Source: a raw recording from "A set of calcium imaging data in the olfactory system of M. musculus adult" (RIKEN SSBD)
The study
In vivo two-photon GCaMP imaging (Olympus FV1000) of the adult mouse olfactory system, from sensory neurons to mitral/tufted cells. The collection was made to compare activity during nasal airflow (natural breathing, artificial sniffing or continuous flow) and during odors at several dilutions.

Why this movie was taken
It is one trial of many, not chosen for what it shows, and may be uneventful. It films olfactory bulb glomeruli (mitral/tufted cell dendrites, inferred); the GCaMP variant is not recorded. Odor: benzaldehyde 1:2000 (inferred from the label 'bz2000'). Artificial sniffing, one cycle per 0.6 s (inferred). Stimulus times are not recorded; onset at about 43 s is inferred from other sampled trials of the series, and the offset is unknown. Both panels show the same 445 x 24 µm strip (0.66 µm per pixel, enlarged 3x). Top, gray: fluorescence, lightly smoothed. Bottom: dF/F against the mean of 36-41 s, 4 µm blur: black no change, red +30%, yellow +80%, white +150% or more, blue -25%, cyan -50%. 262 frames, 0.107 s apart, each the mean of 3 scans, cover 36.0 to 63.9 s of a 70 s recording. Detector offset is not subtracted; motion and bleaching are not corrected, so movement of the tissue can mimic signal.

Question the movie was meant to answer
Does calcium signal in this strip change during the benzaldehyde trial, and if so where, when and in what direction, and does it vary with the sniff cycle?

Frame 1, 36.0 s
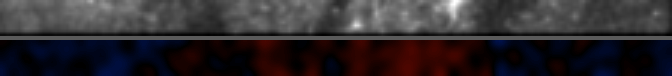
The strip crosses several olfactory bulb glomeruli, where axons of sensory neurons expressing the same odorant receptor converge on mitral and tufted cell dendrites. GCaMP, inferred to be in those dendrites, reports calcium entering as sensory glutamate depolarises them, while periglomerular and short-axon cells restrain the response through inhibition. The finely mottled patches are probably glomerular neuropil, the darker gaps the borders between glomeruli or vessels, and the brightest spots thick dendrites or labelled cell bodies.

In other work, airflow alone drives sensory axons in about half of glomeruli, probably because sensory neurons respond to mechanical force as well as to odor (PMC13116878), so mitral and tufted cells can follow each sniff before any odor arrives. This trial asks what benzaldehyde, expected near 43 s, adds to that rhythm: excitation in some glomeruli, suppression in others, or a change in sniff locking.

For now the system is at its pre-odor baseline. Calcium is very close to its mean everywhere: the neuropil around the two bright dendrites or somata sits about 6% above it, the neighbouring glomerulus between the two dark gaps about 3%, and the flanking neuropil 1–2% below. Because neighbouring tissue differs in sign, the central glomeruli may be at an active phase of the artificial sniff, or in a slower spontaneous fluctuation; one frame cannot separate these from slight tissue movement.

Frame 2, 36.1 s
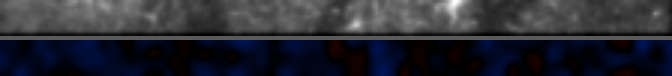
The central glomeruli have lost their modest excess of calcium signal within a single 0.1 s step. The neuropil around the two bright dendrites or somata falls by about 7% of its mean and the neighbouring glomerulus by about 6%, so most of the strip now sits at or slightly below its mean, with only small scattered patches above it. The earlier elevation was therefore not a lasting difference between glomeruli.

If this is neural, dendritic calcium entry paused as the airflow-driven input ended, and pumps and buffers cleared what remained. GCaMP usually takes a hundred to several hundred milliseconds to dim, but a loss of a few percent within 0.1 s asks only for the first part of such a decay. The flanks change by under 2%, so noise shared across the strip is an unlikely cause. The bright dendrites or somata hold their lateral position, though a small shift in depth, perhaps tied to breathing or pulse, remains possible.

A sniff-driven rhythm would bring the central rise back about every 0.6 s, or five to six frames. Until it does, this is a single fall, well before the expected odor.

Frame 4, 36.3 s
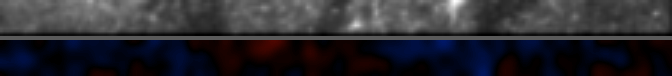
The strip is still at its pre-odor baseline, and the two central glomeruli are both regaining calcium from a low, one slightly ahead of the other. The neuropil around the two bright dendrites or somata bottoms out about 7% below its mean at 36.2 s and has recovered to about 2% below it, while the glomerulus between the two dark gaps, only about 1% low a moment ago, is already about 2% above. If neural, this would mean neighbouring glomeruli take up calcium at slightly different sniff phases. In other work, inhalation-linked latencies vary widely between mitral and tufted cells, even within one glomerulus, while the two cell types overlap heavily in timing (PMC6597857), so a lead need not mark the cell type.

I would not claim a latency here. The difference is a few percent in one frame, no larger than the earlier flicker, and the boundary between the two is not sharp, so noise or slight tissue movement could explain it. The recovery begins about 0.3 s after the opening central elevation, half a sniff cycle, so a 0.6 s rhythm has yet to be shown.

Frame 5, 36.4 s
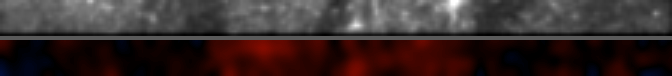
The central glomeruli now take up calcium together: the glomerulus that was ahead a moment ago strengthens to about 9% above its mean, and the neuropil around the two bright dendrites or somata swings from 7% below its mean two frames earlier to about 8% above. The flanking neuropil stays within 2% of baseline. The two central territories therefore share a rise, with at most a small lead of one over the other.

This is better evidence for neural activity than the previous step, because the rise builds over successive frames, weakens in the gap between the two central regions and largely stops at the gap on the far side. Airflow-driven glutamate release from sensory axons, depolarising mitral and tufted dendrites, is a plausible cause. The same central territory was elevated 0.4 s ago, which would fit 0.6 s sniffing if that was a fading response and this is a new one rising. One recurrence cannot establish a rhythm, and slight focus drift remains possible. Odor is not yet expected.

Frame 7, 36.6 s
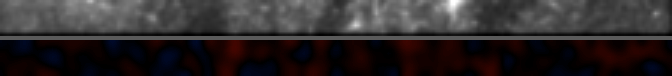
The central glomeruli are losing the calcium they gained, and most of the strip is back near its pre-odor mean. The decline takes about 0.2 s and is staggered: the glomerulus that rose first weakens first, while the neuropil around the two bright dendrites or somata stays elevated for roughly one more 0.1 s step before falling. Only faint patches remain. The flanking neuropil merely flickers by a few percent.

A graded rise and fall confined mostly to the central glomeruli fits a brief airflow-driven input: sensory glutamate release stops, periglomerular inhibition may help end the depolarisation, and pumps clear calcium from the dendrites. The decay is still quick for GCaMP, so slight focus drift may contribute, though the bright structures hold their positions.

This decline falls about 0.6 s after the opening fall, as expected if both end successive sniff responses. That remains tentative; a new central rise near 36.9–37.0 s would strengthen it.

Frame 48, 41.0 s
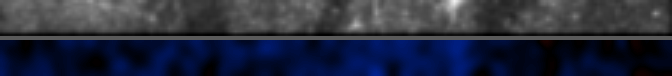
The glomeruli are still in their pre-odor state, and the central ones now show convincingly a calcium rhythm at the sniff rate. Since 36.6 s the neuropil around the two bright dendrites or somata has risen and fallen once every 0.60 s without missing a cycle, usually between about 8% below its mean and 5–10% above. In the latest cycle it climbs from 9% below to 9% above within 0.3 s, then sinks back by 41.0 s. The current low is therefore the gap between inputs, not suppression.

The neighbouring glomerulus follows the same period less regularly. In this cycle it reaches only about 3% and falls first, as it did earlier, so a latency difference is now more plausible than noise. Sniff-driven glutamate release, partly curtailed by periglomerular inhibition, would explain this.

The bright structures move sideways by less than 0.1 µm over the cycle, and the flanks carry only a faint trace of the rhythm, so it belongs mainly to the two central glomeruli. The low does spread weakly into the dark gaps and flanks, so out-of-focus signal or depth movement tied to breathing may contribute. Nothing sustained has developed, leaving this rhythm as the reference for benzaldehyde.

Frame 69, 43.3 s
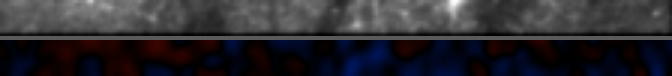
The central glomeruli complete another sniff-paced calcium cycle, with no sustained benzaldehyde response yet. From a shared low near 42.7 s, the glomerulus between the two dark gaps rises first, reaching about 9% above its mean by 42.9 s, while the neuropil around the two bright dendrites or somata is still 10% low at 42.8 s and 3% low at 42.9 s. That neighbour rises above its mean only at about 43.1 s, to 6%, and both fall by 43.3 s.

This lead of about 0.1 s, divided at the gap, repeats the order of earlier cycles, so I now favour a real latency difference over noise. Sensory axons probably deliver airflow-driven glutamate at different sniff phases, or inhibition delays one glomerulus, although focus drift is not excluded.

In this cycle, as in the one before, the leading glomerulus is the stronger, at about 10%, so its weaker rise before 41.0 s was not a fixed property. The flank beyond it also rises by about 5% and lingers faintly, but that is near flicker. Because the lead began before the expected odor onset, I would not attribute it to benzaldehyde.

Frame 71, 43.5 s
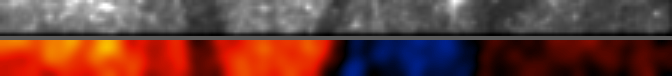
Benzaldehyde has probably reached the epithelium: two neighbouring glomerular territories now fill with calcium well beyond their sniff rhythm. The glomerulus between the dark gaps and the flank beyond it climb together from near baseline to about 16% at 43.4 s and 38% at 43.5 s, with the brightest puncta of the flank nearing 60%. Both remain on the rise, and fine puncta brighten in place. The steps stop sharply at the gap, so tissue movement is unlikely to be the cause.

Sensory axons carrying benzaldehyde-sensitive receptors probably release much more glutamate here, depolarising mitral and tufted dendrites. The rise begins about when the next early sniff response was due, suggesting that the first odor-laden inhalation triggered it.

The neuropil around the two bright dendrites or somata is about 8% below its mean, as deep as its ordinary sniff trough and at the time one was due. That low alone is therefore no evidence of suppression; missing its next peak, near 43.7 s, would be. The far flank has risen only faintly, by about 8%.

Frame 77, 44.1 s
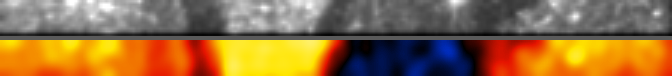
Benzaldehyde now drives three glomerular territories, each on its own time course. The far flank, only faintly raised a moment ago, responds late: its neuropil jumps from about 8% above its mean at 43.5 s to just over 80% by 43.8–43.9 s, with the strongest parts near 110%, then sinks to about 60%. Its fine processes and a bright punctum brighten in place, arguing for calcium entry over movement. Its receptor neurons probably respond later in the sniff, or inhibition delays its dendrites.

The opposite flank peaks near 43.7 s at about 63%, dips to just under 50%, and begins to recover at 44.1 s. The glomerulus between the gaps pauses near 60–65%, then climbs to about 88%, probably because a second odor-laden inhalation adds to calcium not yet cleared.

Around the two bright dendrites or somata, the expected peak at 43.7–43.8 s reaches only about 1% above the mean, against 5–10% before odor, and falls back to about −7%. Sniff drive therefore seems to persist there but blunted, which favours suppression, perhaps by lateral inhibition, though one weak cycle cannot prove it.

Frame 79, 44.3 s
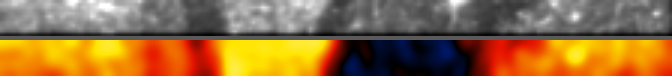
A second odor-laden inhalation has driven the excited glomeruli again, so their calcium stays high while still following the sniff. The flank beyond the middle glomerulus rebounds from just under 50% at 44.0 s to 62% at 44.2 s, as high as its first peak about half a second earlier, and then begins to fall. The glomerulus between the gaps crests near 88% and eases to about 80%, and the far flank pauses at 59–64% after its steep fall. Repeated inhalations probably bring calcium into the dendrites before the last load is cleared, and GCaMP's slow decay would smooth what remains of the rhythm.

The neuropil around the two bright dendrites or somata edges up from about −7% to −3%, when its next sniff peak is due (about 44.3–44.4 s), yet it remains below its mean where pre-odor peaks reached 5–10%. If it climbs no further, this will be a second blunted cycle, strengthening the case for suppression, perhaps through short-axon and periglomerular cells. The change is close to flicker, and reduced sensory input could look the same.

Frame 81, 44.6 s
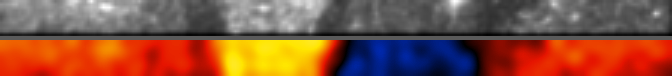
The benzaldehyde response is separating into a glomerulus that holds its calcium between inputs and two that fade. The glomerulus between the gaps dips only to about 73% and is back near 76%, while the flank beyond it falls from about 60% to 38% and the far flank from about 60% to 34%, its bright punctum dimming in place. In the flanks, glutamate release probably lapses between inhalations, or periglomerular inhibition and receptor adaptation cut it back; a rebound near 44.7–44.8 s would favour sniff locking over adaptation.

The neuropil around the two bright dendrites or somata sinks steadily from about −3% to −10%, evenly up to its borders. Its second expected peak thus never reached the mean, strengthening the case for suppression by lateral inhibition or reduced sensory drive. This low is only slightly deeper than pre-odor troughs, so the clearer loss is of the peaks. Because the middle glomerulus holds steady, a shared focus shift is unlikely to explain all these falls.

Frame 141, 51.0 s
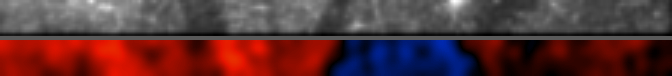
The glomeruli have passed from a strong benzaldehyde response into a smaller one that rises and falls with every sniff. The glomerulus between the gaps loses most of its calcium between 44.9 and 47 s, then declines slowly to a cycle between about 11% at 50.5 s and 27% at 50.9 s. Its swing per sniff stays near 16–20% throughout, so what fades is the calcium held between inhalations. The flank beyond it now cycles at about 17–33%. Receptor adaptation or feedback inhibition of glutamate release could explain the decline; in other work, habituation to prolonged odor arises mainly in the sensory neurons (PMC4585128).

The far flank follows the sniff unevenly. Its larger peaks, 24–37%, often come every second or third inhalation, with weaker ones between, and after 23% at 50.4 s it reaches only about 7% by 51.0 s. All parts of this flank rise and fall together, so the pattern is not noise; inputs near threshold or inhibition outlasting one sniff might cause it.

The neuropil around the two bright dendrites or somata stays below its mean throughout, in the latest cycle between about −15% and −7%. Its swing is roughly half the pre-odor size. Lasting loss of its peaks favours suppression, by lateral inhibition or weaker sensory drive. Its sharp border and excited neighbours make uniform bleaching an unlikely sole cause.

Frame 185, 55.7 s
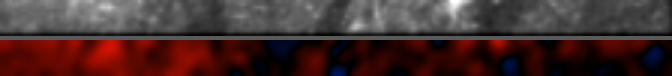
The benzaldehyde response, small but steady for several seconds, breaks off abruptly near 55.4–55.6 s. Until 55.1 s the glomerulus between the gaps still reached about 20–25% on each sniff, the flank beyond it about 24–26%, and the far flank 12–24%, unevenly. Then the middle glomerulus falls to its mean at 55.35 s and its next sniff peak reaches only about 6%. The far flank, at 18% near 55.1 s, sinks to 3% without rebounding, and the opposite flank drops from 18% at 55.6 s to about 14%.

The suppressed neuropil around the two bright dendrites or somata changes the other way within the same sniff. It had peaked at only about −4% at 55.0–55.1 s and sat near −11% at 55.3–55.5 s, then rose to about 5% above its mean by 55.7 s, its first return above the mean since the opening odor cycle.

These opposite changes argue against a shared focus shift. Their suddenness, after seconds of little change, suggests that odor delivery has ended. Lateral inhibition of this neuropil may therefore be lifting; restored airflow-driven input would look similar. One cycle cannot establish recovery.

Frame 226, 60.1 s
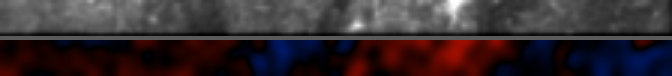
The glomeruli have returned to their airflow-driven rhythm, with after-effects opposite in sign to their odor responses. The neuropil around the two bright dendrites or somata regained its full sniff swing of about 16% within a second, and now rides higher than before odor: it peaks near 15% at 59.3–59.4 s, sinks to about its mean at 59.6 s, and peaks again near 15% at 59.9 s, where pre-odor peaks reached 5–10%. Release from inhibition with a mild rebound is probable, though restored sensory drive or slight focus drift could raise the mean.

The excited glomerulus between the gaps did the reverse. It dropped about 10% below its mean by 55.9 s and stayed low on average for two seconds, its swing intact, before returning to a cycle from about −7% to +6%. Clearance of the odor load together with persistent inhibition or adapted sensory neurons would explain the undershoot. It still leads its neighbour by about 0.1 s, the pre-odor order.

The flank beyond it decays to a few percent and the far flank sits about 2–3% below its mean; both are weakly modulated. Within the dark gap between the middle glomerulus and that flank, a small spot brightens by about 20–25% until 58.2 s and then fades, perhaps a process with its own off-response, or a vessel moving.

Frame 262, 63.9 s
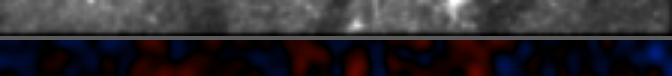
The glomeruli are back in their airflow-driven rhythm, and nothing of the benzaldehyde excitation remains clearly visible. In the latest cycle, the glomerulus between the gaps goes from about −10% at 63.15 s to +4% at 63.5 s, then to −7% by 63.7 s. The neuropil around the two bright dendrites or somata peaks about 0.1 s later, near 10%, and sinks to about −3% at 63.8 s. The pre-odor order and swing are thus restored. Its mean is still about 4% above the pre-odor level, down from about 8% around 58–59 s, so the mild rebound is fading but not quite gone.

The flank beyond the middle glomerulus has lost its residual few percent. The far flank is about 2–5% low with little sniff modulation; slow bleaching, focus drift or lingering suppression could explain that.

Across the trial, benzaldehyde probably excited three territories through sensory glutamate while reversibly suppressing the neuropil around the bright structures. Lateral inhibition fits, but calcium alone cannot exclude reduced sensory drive.

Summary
Sensory axons probably pass airflow and odor signals to mitral and tufted dendrites as glutamate, while glomerular interneurons restrain them. Before odor, the middle glomerulus and the neuropil around the two bright dendrites or somata follow a 0.60 s calcium rhythm, swinging by about 12% and 16%, with the middle glomerulus on average about 0.1 s ahead. From 43.4 s, benzaldehyde probably drives the middle glomerulus and the flank beyond it. The far flank follows about 0.2 s later, and these territories average roughly 60–90% at their peaks. The neuropil around the bright structures instead loses its peaks from 43.7 s, and its mean settles 5–10% below baseline with its swing about halved, probably through lateral inhibition or reduced sensory drive.

Excitation declines over seconds, consistent with adaptation or feedback inhibition, yet remains sniff-paced. It breaks off abruptly at 55.4–55.6 s, when the odor probably stopped. Within the same sniff the suppressed neuropil rises above its mean, and within a second its full swing is back, riding about 8% high with peaks near 15%. The middle glomerulus undershoots by about 6% for two seconds. By 63.9 s excitation is gone and these offsets are only a few percent.

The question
The movie answers clearly that calcium changes, where, when and in which direction. Two territories rise from 43.4 s and the far flank joins by 43.7–43.8 s. The dip of the bright-structure neuropil at 43.5 s is only its normal sniff trough; its suppression begins with the missing peak at 43.7 s and lasts until 55.5 s. Opposite signs across sharp borders, with lateral drift under 1 µm, argue against movement alone. In a companion trial of the same strip, raised airflow without the odor label excites both central glomeruli over nearly the same period, so this neuropil is airflow-driven yet suppressed during benzaldehyde.

Calcium also varies with the sniff cycle. The 0.60 s period is clear in the central glomeruli before, during and after odor; during odor the flank beyond the middle glomerulus follows it too, and the far flank does so unevenly. The middle glomerulus leads the suppressed neuropil in all three periods. However, no airflow record gives the true phase, and movement in depth could contribute. Odor timing is inferred, one trial shows no reproducibility, and the uncorrected detector offset makes percentages approximate.

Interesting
1. Suppression outlasts the strong excitation: the neuropil's mean deepens from about −5% to −9% by 49–51 s while its neighbours fall to roughly 10–20%. Inhibition may saturate or come from glomeruli outside the strip, or sensory drive may be reduced. In other work, suppressive mitral/tufted responses survive block of presynaptic GABA-B inhibition but not block of ionotropic glutamate receptors (PMC8578712), which favours a bulb circuit. I am sure of the persistence, unsure of the cause. Imaging sensory axon calcium here, then blocking GABA-A receptors, could separate these.

2. In the middle glomerulus the swing per sniff stays near 16–20% from about 46 s, while its mean falls from about 40% to 10%. Receptor neurons may lose their tonic drive while still following each inhalation, or calcium load and GCaMP saturation may shape the early cycles. Fairly sure of the pattern. Measure modulation against airflow across dilutions, with a faster indicator or voltage imaging.

3. The far flank responds about 0.2 s after its neighbours and then more strongly on some sniffs than others, often every second or third. Receptor affinity, mucosal airflow or inhibition outlasting one sniff could set this. The odor delay is clear in this trial; the uneven pacing needs repeats. Test repeated trials with faster scanning and varied sniff rate and concentration.

